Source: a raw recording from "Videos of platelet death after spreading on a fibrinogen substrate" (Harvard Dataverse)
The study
The depositors filmed blood platelets by epifluorescence after they had spread on a fibrinogen substrate (100 ug/ml), to follow what becomes of them. There are three source videos; two move between fields and were split at the stage jumps. There is no designated control, and fields from one file are not independent experiments.

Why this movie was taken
It is one recording of a collection, not chosen for what it shows, and may be uneventful. It is a brief view of the second of three fields in its source video (source frames 167-188 of 238, 22 frames); this field's earlier history is not shown. Flow is inferred only from the file name; its rate, direction and timing are unknown. Grey is one fluorescence channel; a membrane or surface label is inferred, and brightness is not a known readout of calcium or viability. Species, label, any agonist, frame interval and time since adhesion are not recorded. Field 46 x 34 um, about 0.096 um per pixel. Focus and stage position vary, so whole-field blur, shifts or brightness changes are likely instrumental. The brightest areas may be saturated. Frames come from a lossy AVI, 4x4 pixel averaged, with fixed contrast and no registration or bleach correction.

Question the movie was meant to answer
Do the spread platelets change in shape, attachment or fluorescence during this brief view, and if so, how?

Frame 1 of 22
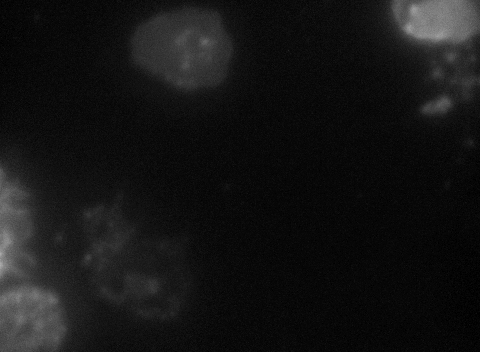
Platelets, small cell pieces without a nucleus, are lying attached to fibrinogen. In other work, platelets bind this protein through the integrin αIIbβ3, whose signalling drives actin to push the edge outward until the cell is a thin sheet with its organelles gathered centrally. Holding that shape depends on adhesion, the cytoskeleton and an intact membrane; spread platelets can later retract, detach, or break up and leave membrane pieces behind. The movie asks whether any of this happens in a short window, perhaps under flow.

The platelets here have already spread, and they are in different states. One isolated cell, about 10 µm across, has a continuous, smooth outline and even label with a few brighter central spots, probably the organelle-rich centre or internalised label. Cells cut off by the field edge are brighter, either thicker or more heavily labelled. Beside one of them lie separate spots and a short rod, possibly shed membrane. Next to the clustered cells, a dim, patchy footprint of roughly platelet size lacks a continuous body: probably a remnant of a platelet that broke up or partly detached, though a very thin or weakly labelled cell would look similar. One frame cannot show when or how these states arose.

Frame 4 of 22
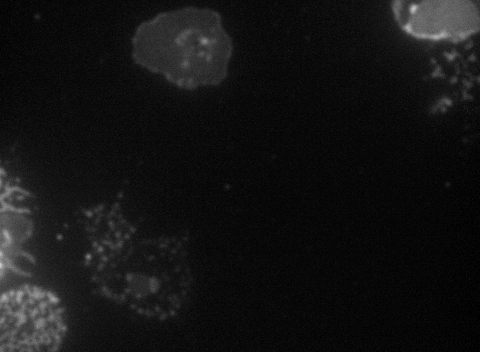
The platelets hold their shape and attachment here. The detail that appears after the first frame comes from refocusing, so it is not new membrane remodelling. The isolated cell keeps its outline, now seen to be gently scalloped with a brighter rim rather than smooth as I first wrote; a surface label would give such a rim where membrane folds at the edge.

The dim footprint resolves into separate spots, some tracing a rounded border around a small continuous patch. This strengthens the reading of a fragmented platelet, possibly two adjoining ones, whose membrane pieces stay stuck to fibrinogen. The neighbouring spread cell is densely mottled, perhaps from membrane vesiculating or folding, and the cell above it bears finger-like extensions that could be filopodia or retraction fibres.

One local change stands out: the short rod loses its outer end between the last two frames while its surroundings stay sharp. That piece probably detached, curled or lifted out of focus. In the same step the platelets dim together by roughly 10-20%, the corner cell most, although most isolated spots on the bare substrate do not. Label or thickness may be falling slightly, or focus may have moved closer to the glass; one step cannot tell these apart.

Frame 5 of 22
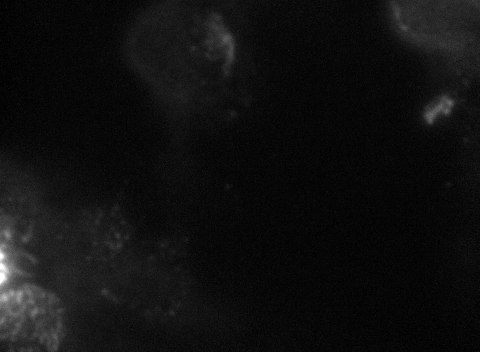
Several platelets abruptly lose much of their contact with the fibrinogen. The isolated cell changes most: its sheet and scalloped rim turn into a broad haze, while a crumpled ridge stands out along one side, just inside the old outline. Isolated spots on the bare substrate stay in place and as narrow as before, so the focal plane is still at the glass and refocusing does not explain the lost sheet. Adhesion most likely fails over much of the cell, through its integrin bonds or their links to the cytoskeleton, and the sheet lifts and crumples while one margin holds. Flow or another mechanical pull could act on separate cells at once; synchronised ballooning on collagen was seen within aggregates but not between them (PMC5459805). The unrecorded frame interval leaves the true speed unknown.

Other cells change together. The corner cell's bright body falls to about a third, leaving a beaded arc in haze, and the spots beside it disappear. Most footprint spots and their patch fade or vanish. The clustered cell loses its upper fingers but keeps the lower ones, and a very bright mass appears, probably membrane gathering into a fold. The mottled cell stays in place, dimmer. The short rod has its outer end again but lies turned by about 15-20 degrees, so it was moved, not shed.

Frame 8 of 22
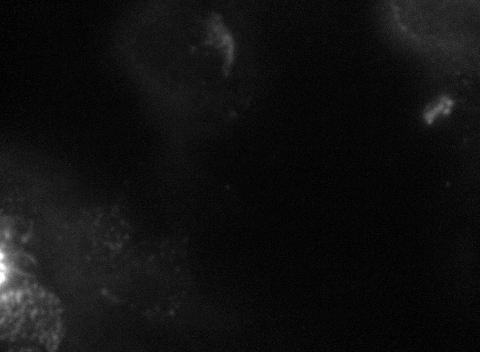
The platelets' anchored parts hold still while the raised membrane spreads into a broader haze, so attachment is uneven across each cell. In the isolated cell the ridge keeps its place and shape, while the surrounding haze dims and its outer margin moves about 1 µm outward, leaving a ring around a darker interior. The corner cell's rim softens and its haze spreads too, and haze grows around the clustered cells. Isolated spots on the bare glass keep their contrast meanwhile, so focus drift is a poor explanation. Membrane farther from the glass probably keeps rising out of the focal plane, as a lifting sheet or perhaps a swelling balloon, with the ridge as a residual adhesion. The haze widens around each cell and no piece is carried away, so a steady flow gains no support, although a brief pull at the start remains possible.

The footprint's surviving spots keep their pattern, as expected of membrane stuck to fibrinogen. Beside the corner cell the earlier bright spots do not return; only a few much fainter ones lie there. The short rod is unchanged. The mottled cell's upper margin blurs next to the bright mass, but its texture and position remain.

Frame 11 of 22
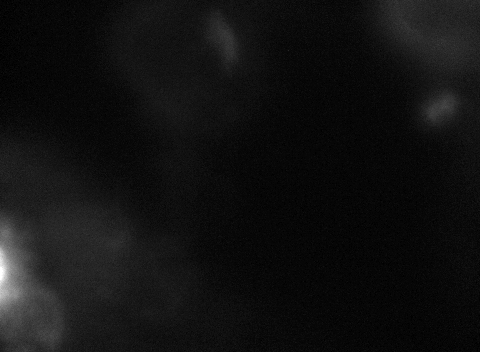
The platelets' raised membrane keeps spreading while their attached parts hold still. For the first two frames after the last note, the isolated cell's ridge, the footprint's spots, the mottled texture and the short rod all hold their pattern. Meanwhile the isolated cell's haze advances by roughly another half micrometre or more, and haze around the clustered cells also reaches farther. Spots on the bare glass do not lose contrast consistently over those two frames, so continued lifting or ballooning remains the better reading.

In the latest frame every structure blurs at once but stays in place, including spots stuck to the substrate, which fits a focus jump and not simultaneous detachment. The lost spots and mottling therefore do not mean that membrane was shed or smoothed.

The isolated cell's broad haze keeps roughly its extent through the jump and does not sharpen as the ridge blurs. Its membrane may lie well away from both focal planes, perhaps raised above a residual adhesion, but this jump cannot show its height because the direction of refocusing is unknown.

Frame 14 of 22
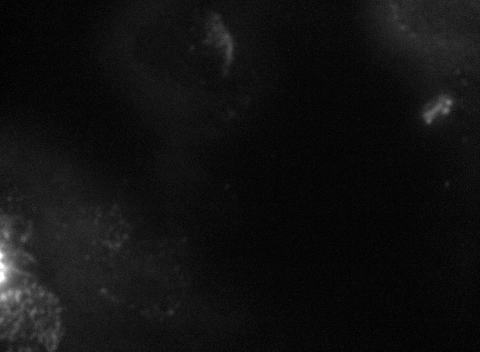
The platelets' substrate-bound membrane is still in place, while the isolated cell's sheet has not returned with it. Once focus recovers, the ridge, the short rod, the footprint's spots and the mottling reappear where they were, confirming that the preceding blur was optical. The lower finger-like extensions beside the bright mass reappear too, but the upper ones lost at frame 5 do not, so that loss was lasting: those fingers probably pulled in or came off the glass.

The isolated cell remains a broad, faint haze around a darker interior, with only the ridge and a few spots resolved. Early on, its sheet and the spots on the glass were sharp together; now only the spots are. This is strong evidence that much of its membrane has left the substrate, as a lifted sheet or balloon, with anchored patches left behind. Likewise, the corner cell shows a beaded line with haze beyond it, perhaps an adherent margin beneath raised membrane. The haze is still slightly wider than before the blur. The contacts stay put over the interval, with no piece visibly carried away.

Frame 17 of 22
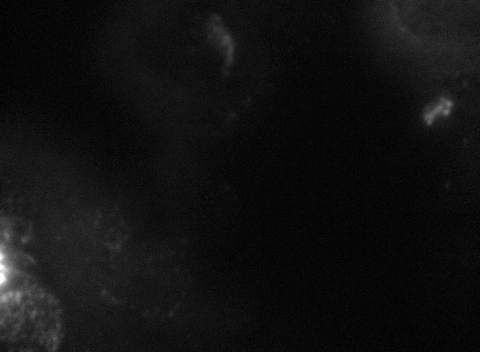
The platelets show no clear change in attachment over this interval. The isolated cell's ridge, the footprint's spots, the finger-like extensions and the mottled cell all stay in place while some of their fine detail softens slightly, so the fading spots and mottling probably reflect a small focus change, not membrane loss. The corner cell's beaded line now looks like a smoother arc, which the same blur could produce without its margin having remodelled.

The short rod stays crisp, and an isolated spot on the glass near the isolated cell changes little. Focus is therefore still close to the glass there, and the lost sheet still reads as raised membrane.

The footprint lies beside and partly within broad haze spreading from the clustered cells, so some of its spots could be contacts beneath raised membrane. But its spots were already discrete before the cells lifted, so a remnant of a broken platelet remains the simpler reading. Nothing is carried away over these frames, so steady flow again gains no support.

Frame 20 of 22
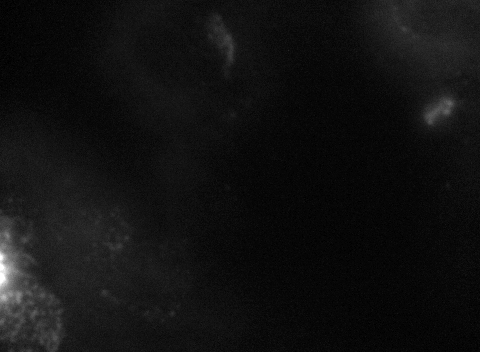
The platelets keep their contacts with fibrinogen, and I see no convincing shedding, retraction or new spreading. The footprint's spots, the isolated cell's ridge and the mottled cell's texture all stay in place. A bead on the corner cell's inner arc becomes distinct again, so the smoother arc in my last note was probably blur and not a remodelled margin.

The main change comes in one step midway: the bright mass glows more broadly over the neighbouring fingers and the mottled cell's upper edge, just as the short rod and nearby faint spots soften. Membrane could be gathering further in that mass, but the shared timing favours a focus shift that brings in more light from thick, raised material. The footprint's spots stay resolved meanwhile, so these structures probably lie at different heights or the field is tilted.

The isolated cell's haze still surrounds a darker interior, consistent with raised membrane around a stable anchored ridge, though its height remains unmeasured.

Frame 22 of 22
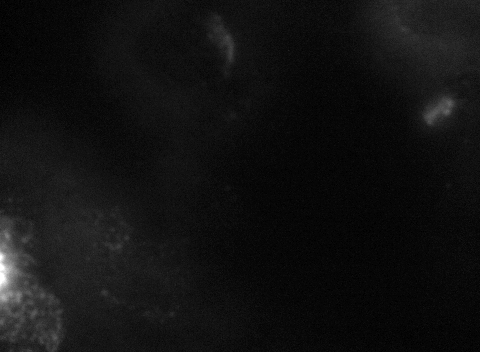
The platelets end the view with their remaining contacts intact, and no new spreading, retraction or shedding over these last frames. The footprint's spots, the isolated cell's ridge, the short rod and the mottled cell's margin all keep their places. Mottling and fingers change too little to read as membrane remodelling.

Across the whole view, the main event is the abrupt loss of contact at frame 5. Before it, the isolated cell's sheet and the spots on the bare glass were sharp together; after it, those spots remain, but the sheet, the corner cell's neighbouring spots and the clustered cell's upper fingers never return. Refocusing alone cannot do that. The isolated cell's ring of haze has since widened around its fixed ridge, from about 5 to 8 µm in outer radius, as expected of membrane rising or ballooning above a residual adhesion. Integrin bonds, their cytoskeletal links or the membrane itself could have failed, and images at several heights with an adhesion marker would be needed to choose. Nothing drifts away downstream, so a steady flow leaves no visible effect, but a brief mechanical pull at frame 5 is not excluded.

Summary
Spread platelets hold onto fibrinogen mainly through the integrin αIIbβ3 (known from other work), while actin and an intact membrane keep them thin. The frame interval is unknown, so times are frame numbers. In frames 1-4 an isolated platelet is a continuous sheet about 10 µm across with a scalloped rim, near brighter cells and a dim, spotted footprint. At frame 4 the cells dim by roughly 10-20% and a short rod loses its outer end. At frame 5, in one step, several platelets lose much of their contact: the isolated sheet gives way to haze with a ridge left at one margin, the corner cell's bright body falls to about a third, and the spots beside it, the clustered cell's upper fingers and many footprint spots vanish. Spots on the bare glass stay sharp, so this is not a focus change. The haze then widens around fixed contacts, fastest over frames 5-10, while glass spots keep their focus. A focus jump blurs everything at frame 11 and then reverses. The contacts left after frame 5 stay put to frame 22, and what was lost does not return.

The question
Yes, chiefly at frame 5. Attachment: much of the isolated cell and corner cell leaves the glass, while the ridge, some footprint spots, the lower fingers and most of the mottled cell stay in place. The short rod turns by about 15-20 degrees between frames 3 and 5 and then holds. Shape: the isolated cell goes from a flat sheet to a ridge within a ring of haze, whose outer radius grows from about 5 µm (frame 5) to 8 µm (frame 22); lifting and swelling cannot be separated at one focal height, and small later focus changes contribute. Fluorescence: it falls sharply at the glass and redistributes into haze, and a very bright mass appears at frame 5; total label cannot be judged because the haze spreads widely. There is no new spreading and nothing drifts downstream. The cause of the lift is not shown: flow or another mechanical pull would fit so many cells changing together, and the gap between frames 4 and 5 may be longer than it looks.

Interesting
1. Separate platelets lift in the same step, and another field of this recording shows a similar abrupt loss. Synchronised ballooning on collagen was seen within aggregates but not between them (PMC5459805), so a shared mechanical pull seems more likely here than cell-to-cell signalling. Confidence: high for the abrupt change, low to moderate for its cause. Test by recording flow and frame times, with fast z-stacks.

2. The isolated platelet keeps a ridge at one margin while haze widens beyond its first outline (frames 5-22). This could be a residual adhesion below a lifted sheet or a balloon; procoagulant platelets balloon in other work. Confidence: moderate for raised membrane, low for ballooning. Test with z-stacks, annexin V and a calcium dye.

3. The footprint's spots are discrete before the lift, and some survive it. They are probably membrane fragments of a broken platelet; in the first field of this recording a spread platelet turns into a perforated network beside a bright mass within a few frames. Some could instead be contacts beneath raised membrane. Test with TIRF or interference reflection microscopy, labelled αIIbβ3 and an actin marker.

4. Neighbouring platelets differ: the mottled cell keeps most of its margin and texture through frame 5, while the isolated cell loses its sheet. Membrane already broken into many attached patches may resist peeling better than an intact sheet, which is a guess. Test by following single cells from adhesion through controlled flow.

